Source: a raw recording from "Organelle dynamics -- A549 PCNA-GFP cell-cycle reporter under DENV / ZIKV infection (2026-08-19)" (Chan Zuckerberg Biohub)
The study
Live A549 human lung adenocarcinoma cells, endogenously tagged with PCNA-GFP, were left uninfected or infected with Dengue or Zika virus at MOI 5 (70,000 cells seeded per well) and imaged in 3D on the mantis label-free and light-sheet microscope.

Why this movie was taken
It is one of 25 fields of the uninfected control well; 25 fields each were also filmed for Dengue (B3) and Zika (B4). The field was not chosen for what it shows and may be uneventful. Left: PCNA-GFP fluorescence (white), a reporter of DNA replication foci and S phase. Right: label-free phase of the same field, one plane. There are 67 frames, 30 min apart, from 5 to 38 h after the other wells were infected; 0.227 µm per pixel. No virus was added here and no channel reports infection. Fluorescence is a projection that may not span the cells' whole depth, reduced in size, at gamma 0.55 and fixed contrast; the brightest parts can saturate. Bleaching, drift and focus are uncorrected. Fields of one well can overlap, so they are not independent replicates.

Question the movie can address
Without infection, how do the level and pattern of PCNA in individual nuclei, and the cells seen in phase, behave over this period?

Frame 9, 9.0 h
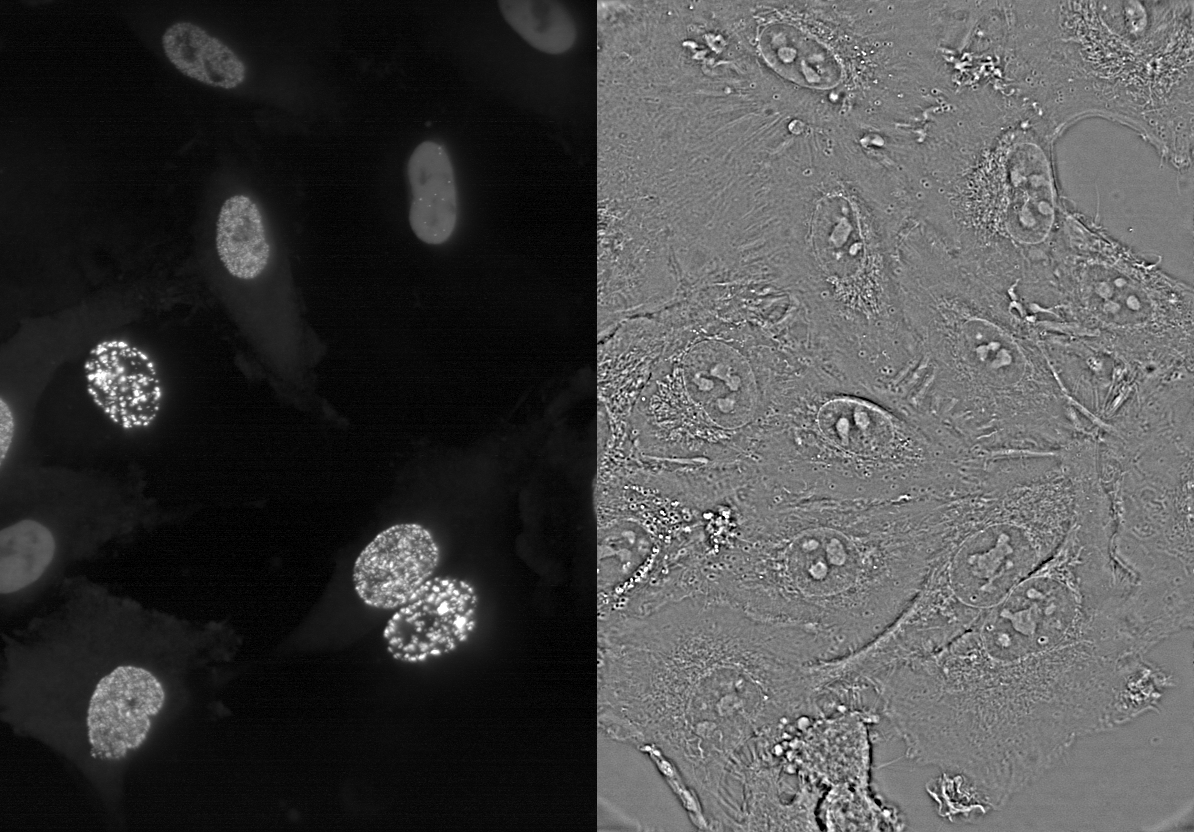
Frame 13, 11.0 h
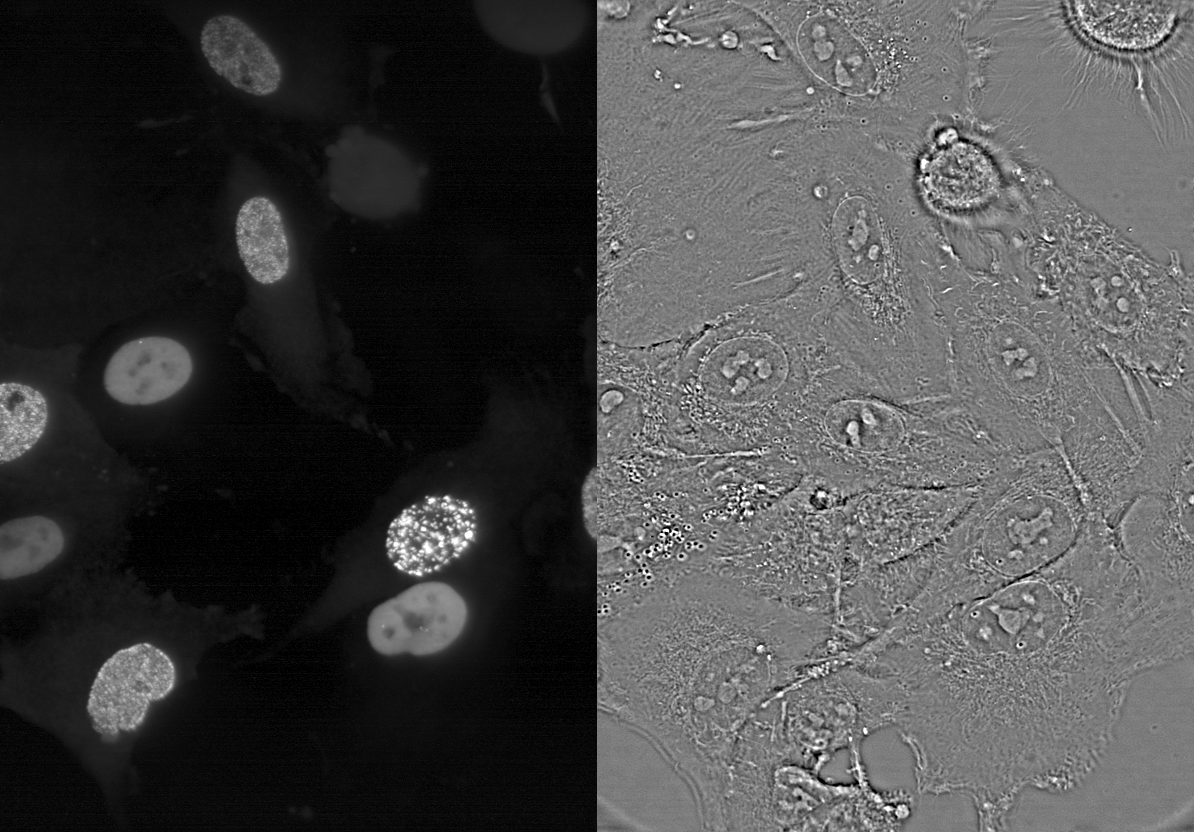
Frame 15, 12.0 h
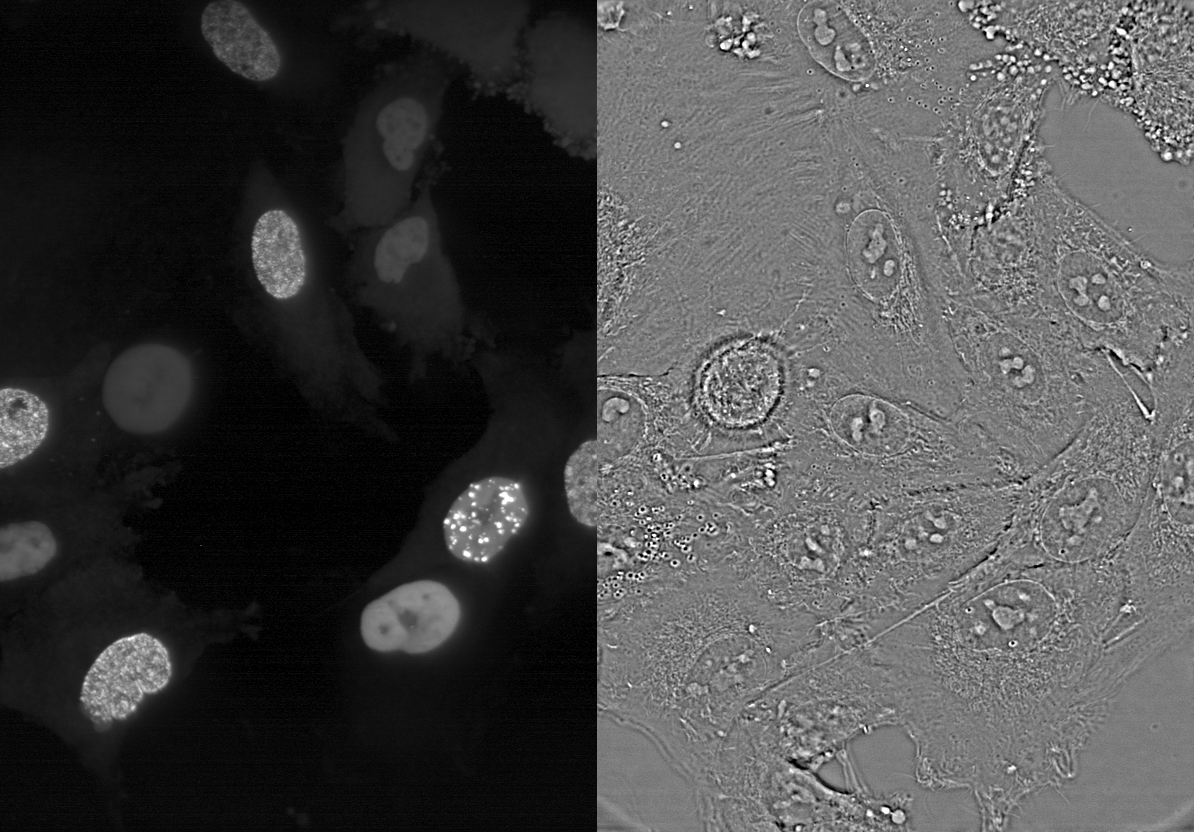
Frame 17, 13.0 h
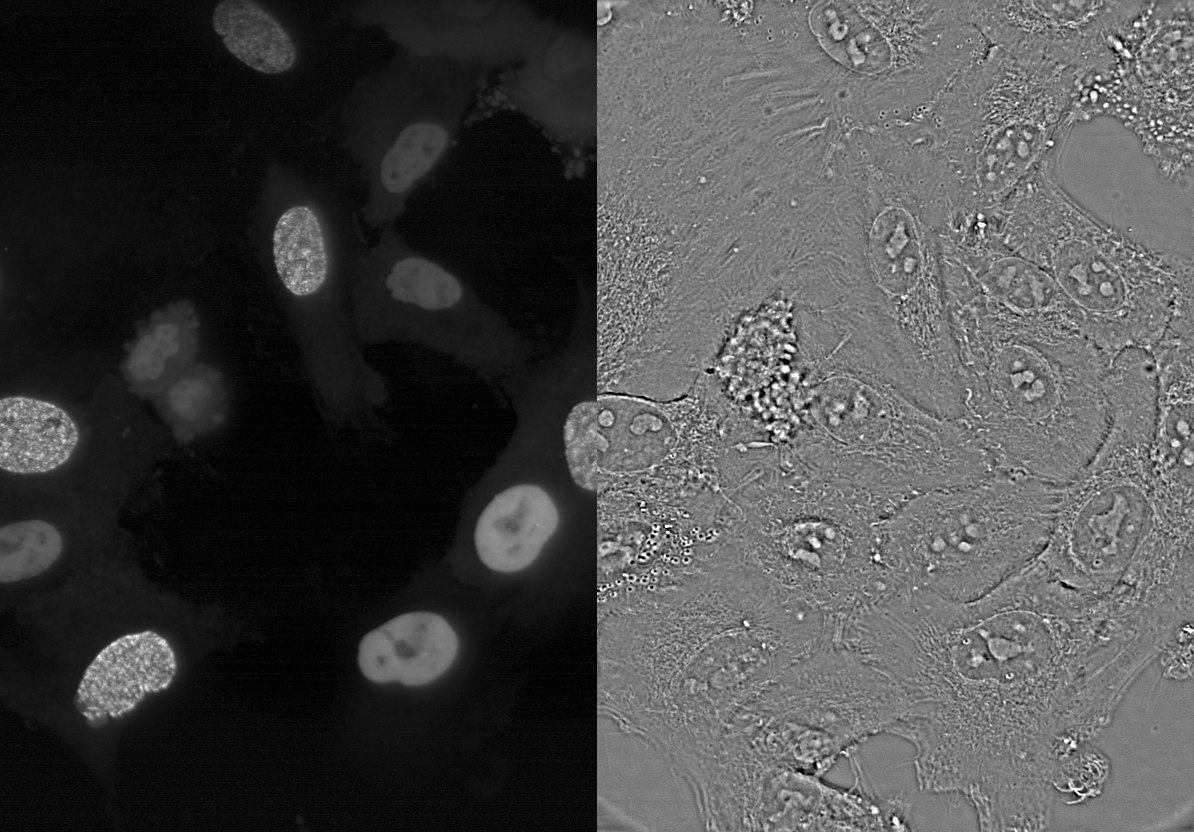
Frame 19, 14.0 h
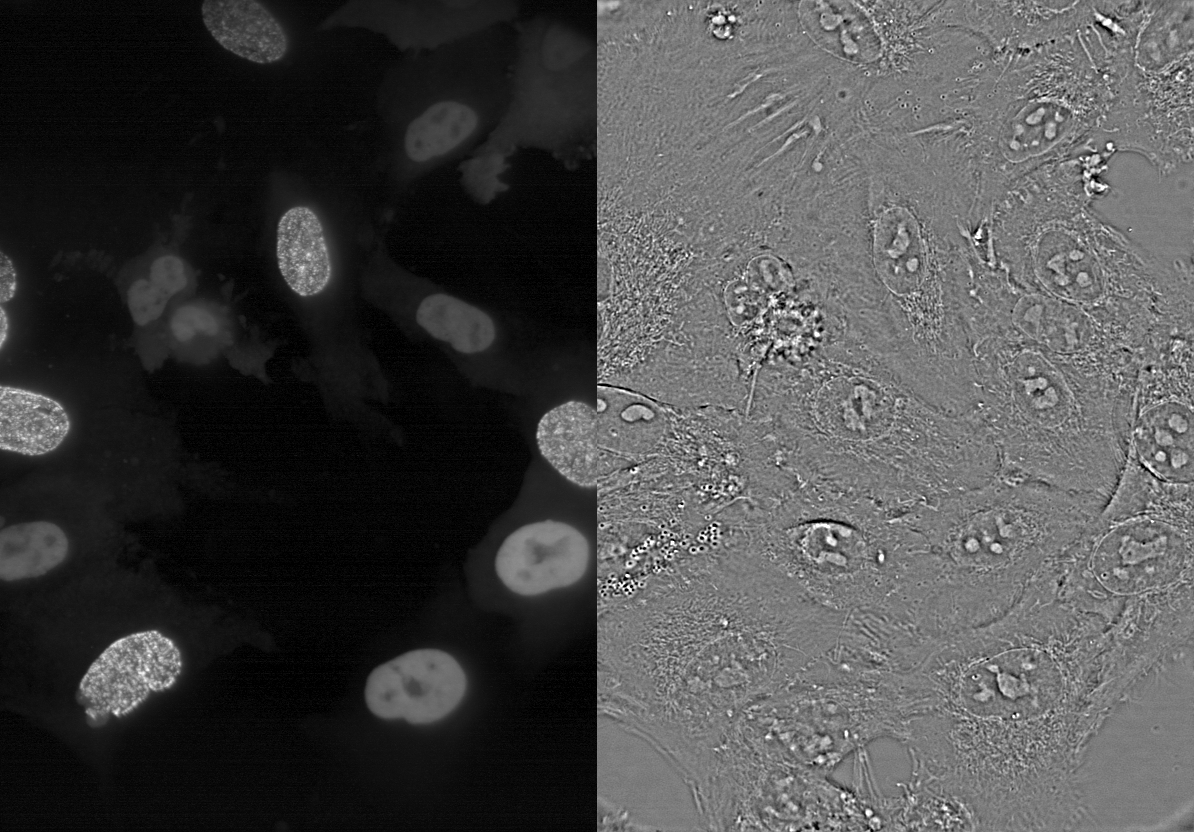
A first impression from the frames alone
Persistence of the last PCNA points after S phase seems to track the length of G2. Seen: most nuclei end S phase as an even PCNA pool with a few residual points, but the points last for different times. In the indented and oval nuclei they vanish within about 0.5 to 1 h, and mitosis follows about 2 to 3 h after S. In the earlier-finishing G2 neighbour, points remain near 13 h and mitosis comes only about 7 h after S. In the binucleate cell, tiny points last for hours and no mitosis is seen. Inference: these points may mark late or difficult replication or repair, and cells that clear them slowly may delay mitosis. Known: unfinished replication and damage can delay mitotic entry. The sample is small and was noticed after the fact, so this is a hypothesis.

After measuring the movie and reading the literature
Leftover PCNA dots poorly predict when cells divide
After copying their DNA, 5 of 32 uninfected lung cancer cells kept several fixed PCNA dots for 3.5 hours or more; three of these divided late, but two divided on time, and most late-dividing cells had few dots, so the dots do not reliably predict delay.

The idea tested is that cells which clear their last PCNA dots slowly after S phase also wait longer before mitosis. The main movie does not support it: over seven divisions the correlation is 0.02. Its longest G2, 7.5 h in the earlier-finishing neighbour, had no counted dots after 1.5 h, and the indented nucleus cleared quickly yet took 4 h, not 2-3 h. The binucleate cell does keep sparse dots for hours and is not seen to divide.

Across five fields of one well I scored 32 intervals, with G2 from 2.5 to 9 h. Dots remaining 1.5-2 h after S correlate weakly with G2 (rho 0.35, p 0.049, bootstrap interval 0.00-0.64). The relation falls to 0.17 without three nuclei. A landmark test of remaining time gives rho 0.24-0.36, and -0.16 to 0.17 without those three. Seven of eleven long G2 phases (5.5 h or more) had fewer than two dots.

What is seen with more confidence is the persistence itself. In 27 of 32 nuclei the dots are nearly gone within 2 h. Five keep at least two dots for 3.5-8.5 h; their G2 lasted 4, 4.5, 7, 7 and 9 h. Two more nuclei with lasting dots were not seen to divide, one of them partly out of frame later. In five nuclei tested, dots matched from frame to frame two to three times more often than random points as the nucleus moved, so they are not noise. Cells with three or more dots at 1.5-2 h had longer G2 (n = 5, permutation p 0.011), but that cut-off was chosen after the fact and two or more dots gives p 0.094.

Clearing the dots is not required for mitosis. Two of 29 cells had at least two dots in the last scored frame, one with a 9 h and one with a 4 h G2, though prophase texture can add false dots. Eighteen of 32 waited 3 h or more after their dots were nearly gone.

The projection may miss dots out of focus, and brighter nuclei gave more dots (rho 0.38), so counts are biased; neither easily makes co-moving dots. Cause is untested: there is no synthesis or damage marker, and aggregates or abnormal ploidy remain possible.

The nearest opened paper defines G2 onset by the last PCNA focus (PMC3447815). G2 synthesis under mild stress is known (PMC9226383). I found no print comparison of residual PCNA dots with G2 length in untreated cells. A test needs all 25 fields in 3D with EdU and 53BP1 or RPA.

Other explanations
1. No relation; a few extreme cells picked after the fact. For: interval touches 0, rho 0.17 without three cells, landmark rho falls to -0.16, 0.02 in main. Against: >=3 dots gives p 0.011, but with n = 5 and no correction. About 50%.
2. Part-whole effect: dots cannot outlast G2, so last-dot times rise with it. Explains part of rho 0.48 for last single dot; fixed-lag counts avoid it and still give 0.35.
3. Noise, compression or gamma. Brighter nuclei give more dots (rho 0.38), against my reading; brightness is unrelated to G2 (rho -0.12). Chromatin texture at prophase can add false dots in the last frames. For the long-lived, co-moving dots about 5%.
4. Inert PCNA-GFP aggregates: stable position fits. Against: they follow late-S foci, fade over hours, and are nearly absent in G1-like nuclei. About 15-20%; not excluded.
5. Abnormal nuclei or ploidy cause both: the 0001 lobed, binucleate main and large 0077 nuclei fit; area against G2 rho 0.29, p 0.11. About 30% as common cause.
6. Time in movie or phototoxicity: S-end time against G2 rho 0.04; not supported as a trend.
(4 and 5 can hold together with others.)

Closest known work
Nearest: PMC3447815 (opened): live endogenous PCNA in HeLa; G2 begins at resolution of the last PCNA focus, 129 +/- 15 min before nuclear envelope breakdown; foci immobile. Same readout. Left as new here: cell-by-cell comparison of residual dots with G2 length in untreated A549, with the wait after losing dots (fewer than two left) ranging 0.5-7 h.
PMC9226383 (opened): under mild replication stress DNA synthesis continues through G2 into mitotic entry and relieves an ATR block. Closest concept; aphidicolin and EdU, not spontaneous PCNA dots.
PMC6039720 (opened): PLK1 activity appears when the bulk of PCNA foci disappear; replication brakes mitosis. Does not test a few residual dots.
PMC5364389 (opened): spontaneous S-phase damage and p21; p21 level correlates with G2 length (R about 0.5). No residual PCNA dots in the passages read.
PMC11876327 (opened): A549 PCNA reporter cells, p21-dependent G2 arrest after chemotherapy. No spontaneous dots in passages read.
PMC5464964 (opened): endogenous PCNA reporter, S/G2 from granularity. No residual-dot analysis in passages read.
PMC4956615 (abstract only): PCNA retained into G2/M in elg1 yeast.

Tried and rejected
First spot rule was too strict for faint dots and was replaced. Automatic mitosis calls failed when tracks broke, so frames were read by eye. Dropped: one edge-cut nucleus, nuclei leaving view, the second track of the lobed 0001 nucleus, an asynchronous multinucleate cell in 0098. Two 0098/0127-type missed S ends found in a check were not all added; one (0098, f44 to f50, G2 3 h, few dots) is outside the 32. The edge-flag check found no cut nuclei in the first 2 h among the 32, but mask erosion could hide slight cuts. My first draft said persistent dots mark long G2; two of the five such dividing cells had G2 of 4 and 4.5 h, so this was narrowed. Many tests without correction; p values near 0.05 are weak. Not possible here: EdU, damage markers, 3D counts, other 20 fields.

